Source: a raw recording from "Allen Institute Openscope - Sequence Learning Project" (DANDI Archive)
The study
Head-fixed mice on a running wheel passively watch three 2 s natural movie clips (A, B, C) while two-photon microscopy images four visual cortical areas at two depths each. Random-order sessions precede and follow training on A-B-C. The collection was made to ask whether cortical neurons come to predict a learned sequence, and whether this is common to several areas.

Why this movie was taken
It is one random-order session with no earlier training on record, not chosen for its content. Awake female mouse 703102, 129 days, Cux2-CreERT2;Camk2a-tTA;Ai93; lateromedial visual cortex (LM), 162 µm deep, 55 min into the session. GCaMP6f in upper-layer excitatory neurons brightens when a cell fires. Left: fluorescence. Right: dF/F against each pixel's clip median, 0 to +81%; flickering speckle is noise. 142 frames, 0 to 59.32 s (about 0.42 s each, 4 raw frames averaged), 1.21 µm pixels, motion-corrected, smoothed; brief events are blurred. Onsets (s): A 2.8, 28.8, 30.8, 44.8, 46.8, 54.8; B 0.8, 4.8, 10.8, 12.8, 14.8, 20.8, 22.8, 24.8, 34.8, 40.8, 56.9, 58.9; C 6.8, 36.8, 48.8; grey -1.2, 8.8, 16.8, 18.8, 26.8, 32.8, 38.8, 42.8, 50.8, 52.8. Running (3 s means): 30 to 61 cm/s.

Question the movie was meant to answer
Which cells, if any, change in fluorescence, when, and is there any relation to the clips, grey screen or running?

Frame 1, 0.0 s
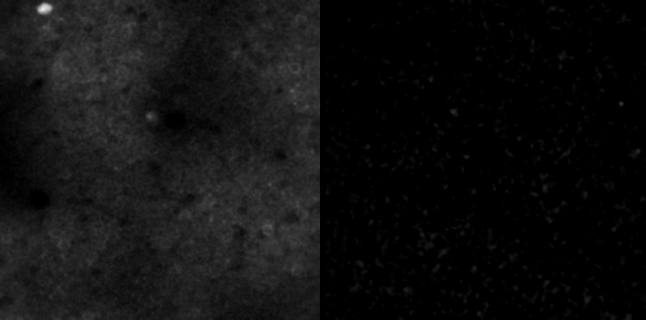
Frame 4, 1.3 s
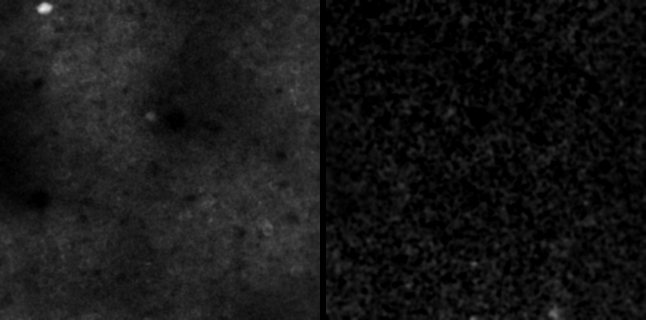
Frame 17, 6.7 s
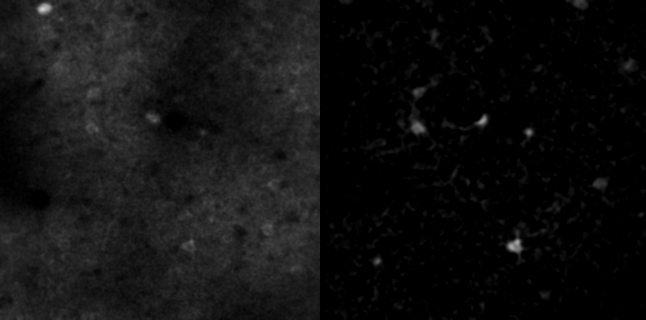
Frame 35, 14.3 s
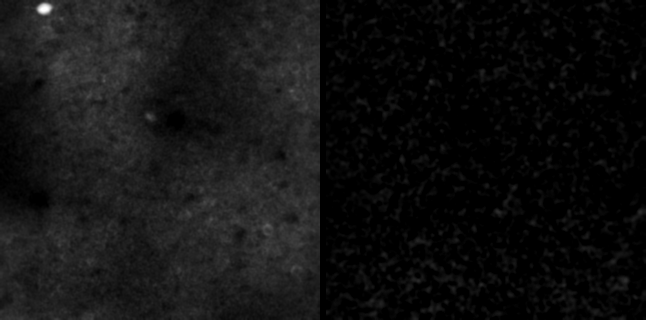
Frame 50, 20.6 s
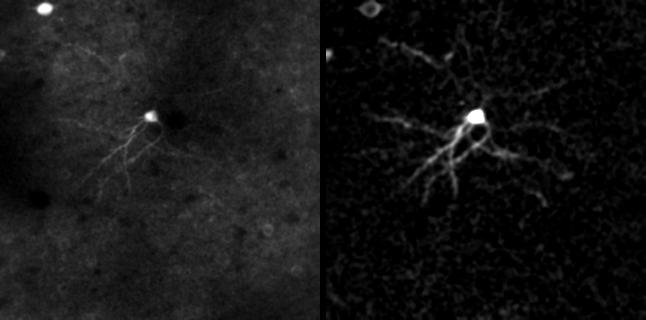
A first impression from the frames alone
The two neurons that burst under grey are also the two brightest resting somata in the field. At 0.0 s, before any burst, raw fluorescence already singles out these two cells. They later give the largest bursts with the widest lit arbors, mostly under grey. High resting GCaMP signal and bursting could share a cause: heavy expression altering excitability, tonic firing that raises baseline calcium, or a genuine high-activity subclass of layer 2/3 cells. Mismatch-type neurons proposed elsewhere, which signal missing visual flow during running, would also favour grey while the mouse runs. The notes treat brightness and grey preference separately, and their coincidence bears on whether the grey response is physiology or an indicator effect. With two cells, chance is possible.

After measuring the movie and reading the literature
Brightest two neurons favour grey; no general link
In this one minute the two neurons that glow most at rest are also the only two of 25 clearly driven by the grey screen, but five days later only one of the two still prefers grey although both stay brightest, and across 163 other active cells in five fields resting brightness says nothing about grey preference.

Tests that came out against a link, or could not be run, come first. Across 163 active cells in five movies, without the two in question, resting brightness is unrelated to grey preference (pooled rho 0.0003). In the same field five days later both cells are still brightest, but only one of two prefers grey. Expression, firing, cell type and a still/running comparison in the same cell could not be tested.

The observation itself is real. Two neurons in LM are the brightest at rest and light arbors of 1287 and 1140 px against 301 px for the next cell. After removing their own dendrites they are the only two of 25 cells significantly driven by grey: the edge cell strongly (index 0.91, p=0.0002), the vessel-side cell less securely (0.50, p=0.013, 0.07 under another assumed decay). That the two grey cells are the top two in brightness has a chance of 1 in 300, but it was noticed afterwards. The edge cell was already rising at 0.0 s, and its core is capped, so its size is a lower bound.

The same field was refound by vessels and somata (r=0.89). The edge cell keeps its grey preference there (p=0.0004; 0.006 uncapped) and is the only grey cell found in that minute. The vessel-side cell gives one event of 17% and no grey preference; with so few events, the safe statement is that it was nearly silent while remaining bright. Other cells significant for grey in other planes are mostly of ordinary brightness, but only 13 of 163 pass p<0.05 where about 8 are expected, so they are weak individually.

Day-129 somatic decays are slow (about 1.5-4 s against 0.5 s elsewhere), which suggested heavy indicator. On day 134 the same cells decay in 0.3-1.1 s, so slow decay is not a fixed trait and I do not claim an indicator effect. Smaller events that day are a caveat.

Averaging, smoothing or display could not make a branching, grey-locked response. A one-minute excerpt could have produced the vessel-side cell's preference.

Grey or low-contrast preference is known in Cux2-line layer 2/3 cells, with running enhancing low-contrast responses (PMC7591255). What remains is one LM cell with a grey preference on two days, brightest in its field for reasons not determined. A rare bright grey-active class is not excluded: three outlier cells seen, the third leaning grey without significance.

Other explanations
1) HEAVY EXPRESSION ALTERS EXCITABILITY AND CAUSES GREY BURSTS (about 8%). For: extreme brightness; slow decay on day 129. Against: decay is not slow on day 134 in the same cells (s1 0.46-1.09 s, s2 0.33 s, though events are smaller), s2 bright but near silent, and nothing in excess expression predicts locking to grey. Expression not measured; my centre/rim index for nuclear filling failed.
2) TONIC FIRING RAISES BASELINE (about 7%). For: s1 rarely reaches its floor on day 129. Against: s2 almost flat for 59 s on day 134 yet bright. Steady calcium without events is untested.
3) RARE BRIGHT, GREY-ACTIVE OR MISMATCH-TYPE SUBCLASS (about 12%). For: s1 on two days; rec_16014823 outlier leans grey. Against: s2 on day 134; running relation in s1 not significant (n=11 grey slots, rho 0.42, p=0.20; a slot at 61 cm/s was nearly empty); clips are open-loop, so no mismatch was delivered. Molecular identity untestable here.
4) s2's grey preference is a chance run of bursts (about 10% within the first explanation): p depends on decay assumed and it does not repeat.

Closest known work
Nearest: PMC7591255 (opened, passages). Same: Cux2-line layer 2/3 GCaMP6f cells, many low-contrast-preferring, cells suppressed by contrast counted, low-contrast responses enhanced by running. Differs: V1, gratings; no brightness test in the passages read. Left as new: only one LM cell keeping grey preference over five days, and a null brightness relation in 163 cells.
PMC10849505 (opened, passages): 'gray responsive' layer 2/3 V1 cells, number about unchanged by training; cells not tracked.
PMC9699699 (opened, passages): nucleus-filled GCaMP cells show slower, smaller, rarer events; ours on day 129 are slower but larger.
PMC5604087 (opened, passages): epileptiform events in 1 of 7 Cux2;Camk2a-tTA;Ai93 mice; ours are single-cell bursts lasting seconds.
PMC7614465 (opened, passages): high-EGR1 neurons correlate with running and mismatch.
PMC5289925 (opened, abstract and passages): highly active excitatory cells keep stable visual-context modulation over 14 days.

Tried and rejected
My first version attributed slow decay to indicator content; the day-134 decay test came out against it and I withdraw that. Prolonged firing is as good an account of day 129, although s2's dendrites darken while its soma is bright. Nuclear-filling index failed. First population pass counted dendrites as grey cells; merged in a check. Population list for day 134 missed s1 (threshold on strong events), so it was tested separately. Running gain not significant. Positive controls: the drive test finds s1 on both days; the rank test finds brightness against peak dF where present (rho 0.51, 0.44), which is partly expected because dF scales with indicator.
Processing: averaging 4 raw frames and smoothing blur events but cannot create a branching arbor or lock it to grey. The fixed contrast caps s1 (repeated with uncapped pixels). The dF/F panel uses the clip median, which makes s1's ring and understates it, so I used raw-scale floors. Capping may also lower the brightest ranks in other movies. The one-minute excerpt could have produced s2's grey preference.

